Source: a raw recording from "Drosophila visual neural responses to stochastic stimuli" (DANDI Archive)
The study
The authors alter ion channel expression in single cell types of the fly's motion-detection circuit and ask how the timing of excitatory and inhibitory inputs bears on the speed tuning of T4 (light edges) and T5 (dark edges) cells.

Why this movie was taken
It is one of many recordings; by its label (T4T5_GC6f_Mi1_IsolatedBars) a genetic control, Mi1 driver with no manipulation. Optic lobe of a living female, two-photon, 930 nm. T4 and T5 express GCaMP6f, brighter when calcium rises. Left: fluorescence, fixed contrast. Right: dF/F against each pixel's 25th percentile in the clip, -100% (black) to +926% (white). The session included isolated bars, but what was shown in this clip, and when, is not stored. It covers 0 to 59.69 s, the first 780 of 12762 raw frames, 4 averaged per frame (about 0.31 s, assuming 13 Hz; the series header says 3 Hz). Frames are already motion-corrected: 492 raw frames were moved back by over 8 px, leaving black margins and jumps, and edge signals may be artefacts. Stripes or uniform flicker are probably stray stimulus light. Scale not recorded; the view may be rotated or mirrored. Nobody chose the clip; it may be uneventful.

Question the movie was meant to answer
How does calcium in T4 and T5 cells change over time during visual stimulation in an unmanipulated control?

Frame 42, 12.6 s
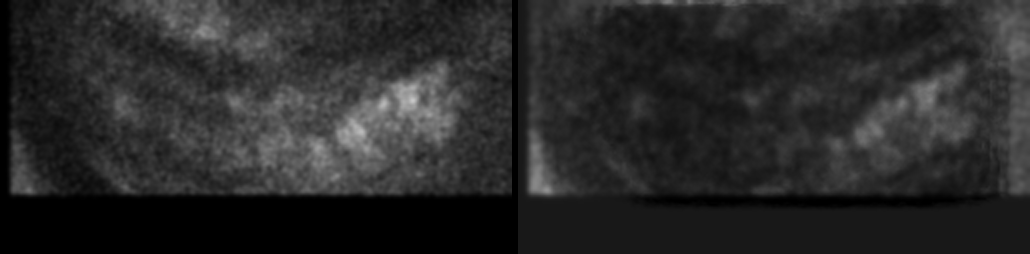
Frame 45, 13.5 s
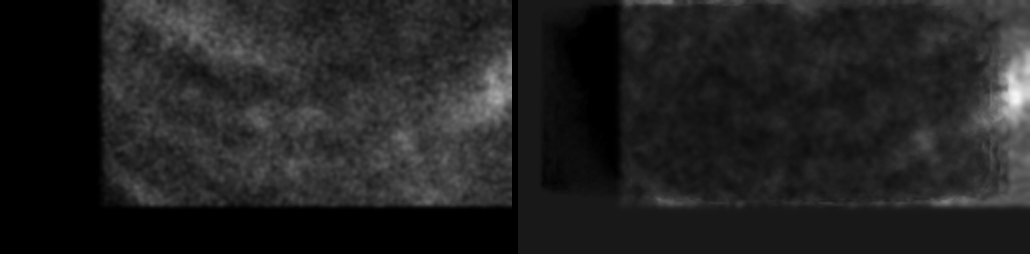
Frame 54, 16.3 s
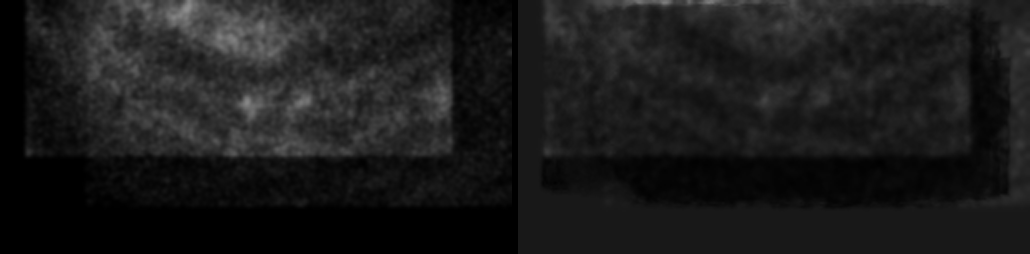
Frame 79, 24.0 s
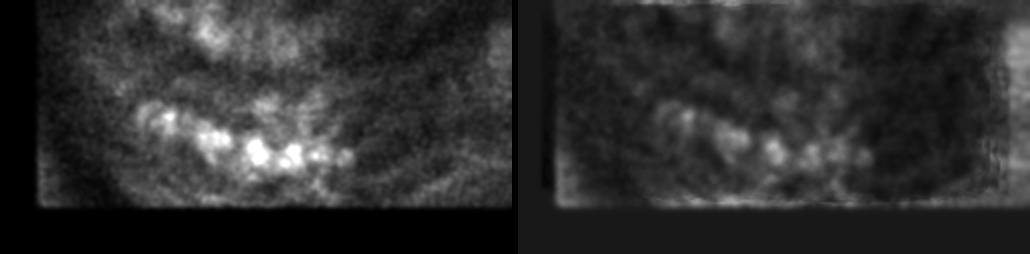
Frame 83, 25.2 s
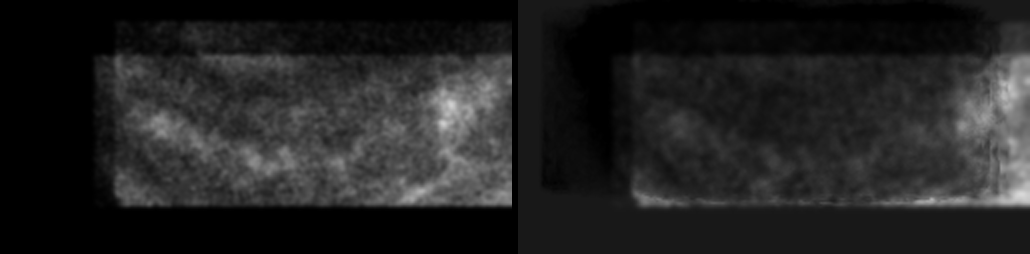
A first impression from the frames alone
The brain appears to move in a repeatable way with each forward wave, perhaps an optomotor or retinal movement. Seen: the corrected field is displaced to the same side at or near all three forward-wave starts (10.2, 23.7 and 59.7 s). It crosses neutral as each completed wave passes the bend (12.6 and 24.0 s), and lies on the opposite side as the wave reaches the far arm and for about 2 s after (13.5-15.1 and 25.2-27.1 s). The reverse waves show no clean mirror image. The displacement has the opposite sign to what I would expect if registration simply pinned the bright activity in place. Established knowledge: moving scenes evoke steering and retinal movements in flies. Inference: a stimulus-locked movement may pull the tissue. It would also mean that focus and margin errors are phase-locked to the stimulus and do not average out, which matters for the lingering far-arm signal.

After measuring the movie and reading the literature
Apparent brain shifts are probably image-alignment errors
Black margins that seem to show a fly's brain swinging with each wave of activity are most likely places where automatic image alignment slipped and was later undone, because the tissue itself stays nearly still in the scanned field.

First, what could not be tested. The archived shift vectors and uncorrected frames were unavailable, so the alignment error is inferred. The opposite-edge test works only for right-lost frames. The source paper could not be opened.

As an edge or bar crosses the fly's view, calcium sweeps along the curved T4/T5 layers. The first reader saw black margins switch sides as forward sweeps began and ended, and suggested that the visual motion pulls the tissue. The margins and their timing at three forward waves are real, in one fly. But large margins are as common between waves (51 of 126 frames) as during them (23 of 56).

A margin is not itself a displacement. The processing of this clip produced it: stored frames were motion-corrected, then strongly shifted ones were moved back with lost parts left black. A right margin then means the archived alignment had pushed the frame right. Averaging four frames adds the ghost edges.

Two measurements support this. When the right side is missing, the left scan edge stays within 2 pixels of nearby intact frames in 48 of 48 frames. The layer texture stays within 10 pixels in 86 of 87 margin frames, although the matcher recovers imposed 30-45 pixel shifts in 34 of 40 frames here and 40 of 40 in another fly. So the tissue does not move by the tens of pixels that the margins suggest. Against a perfectly still brain, right-lost frames in this fly scatter more than intact ones (28 of 48 within 4 pixels against 81 of 105); a few pixels of movement, or poorer matching of cropped frames, remain possible.

The forward-wave pattern repeats in 0 of 5 other movies. All show waves at about the same times; three have almost no large shifts.

Activity position is a plausible trigger, not a proven one. With the sign corrected, 26 of 30 slip events in three flies push the frame in the direction expected if alignment pulls bright tissue towards a template. This count was chosen after seeing the traces. Frame by frame the link is strong in the main movie (rho -0.44, 0 of 175 circular shifts as extreme), short of significance in one fly (6 of 89; all pushes leftward) and absent in the other (65 of 175). A simple brightness-matching model predicts slips weakly.

The nearest opened paper reports activity-biased motion estimates in fMRI; some fly imaging registers on a calcium-insensitive channel. Retinal tracking in flies is established, but nothing here needs it. What remains is a caution for this recording: check its alignment before use.

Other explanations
1. Real stimulus-locked brain movement (steering or retinal muscles), correctly compensated: about 4%. For: flies move their retinas to follow motion; the forward-wave timing in this fly. Against: true compensation should change which tissue lies at the left scan edge, yet that edge is fixed in 48/48 frames; jumps of tens of px both ways between successive frames without visible shear; margins equally common between waves; no repeat in 5 other flies. Edge geometry alone would also allow a true shift if the clip maker's move equalled the slowly drifting baseline in every frame: implausible, not strictly excluded without the shift vectors.
2. Small real movement (a few px), seeding alignment errors: about 10-15%. For: main right-lost frames scatter more (28/48 within 4 px, max 16, against 81/105, max 10), and the residual correlates weakly with the margin (Spearman 0.27, p = 0.01, slope 0.04). Against: no such scatter in other2 (21/21 within 4 px). Cropped, brighter frames could also match less well.
3. Registration failures whose timing is unrelated to activity position: about 35-40%. For: 40% of between-wave frames affected, other2 not significant, weak naive model. Against: 26 of 30 events have the predicted sign.

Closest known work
Nearest opened: PMC12247554 (passages): brain activity biases fMRI motion estimates; it cites Freire & Mangin 2001 on spurious activation-correlated motion estimates. Same: apparent motion correlated with activity. Differs: small fMRI biases, not gross slips in fly two-photon data. Left as new: only a note that this archived recording, and to a lesser extent two others, carry such slips; no biology.
PMC12214772 (opened, passages): freely moving Drosophila larvae, registered on a calcium-insensitive red channel. Same: avoids this hazard. Differs: the passages do not report this failure.
PMC9518861 (opened, one passage from the abstract): motion contaminating activity, the reverse problem.
PMC10103069 (opened, passages): fly retinal muscles track visual motion; the passages read do not report optic-lobe displacement of this kind.
PMC6305597, PMC9142688, PMC5559509, PMC9088923: two-photon motion-correction methods, not opened (abstract openings only).

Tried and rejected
Margin taken as tissue displacement: rejected by fixed opposite edge and texture matching.
Other3's 40 px texture offset in the first 30 s looked like movement, but its right scan edge is offset by about 36 px, so tissue and scan field move together: a registration baseline change, excluded from the counts.
Activity centre over the first window could be biased by black margins; repeated with a tighter window and intruding frames dropped: main -0.48 to -0.44, other2 still not significant.
Naive cross-correlation as a full model of the slips: weak.
'Slips happen during waves': rejected in main, 41% against 40% between waves.
'No mirror image in reverse waves': partial mirror only. Left loss as the second reverse wave starts (50%, 25%, 75% of frames in main, other2, other3) and right loss as the first ends (20%, 80%, 20%); but main shows no loss at R1 start and 20% LEFT loss at R2 end.
A check failed (syntax error) and gave no result.

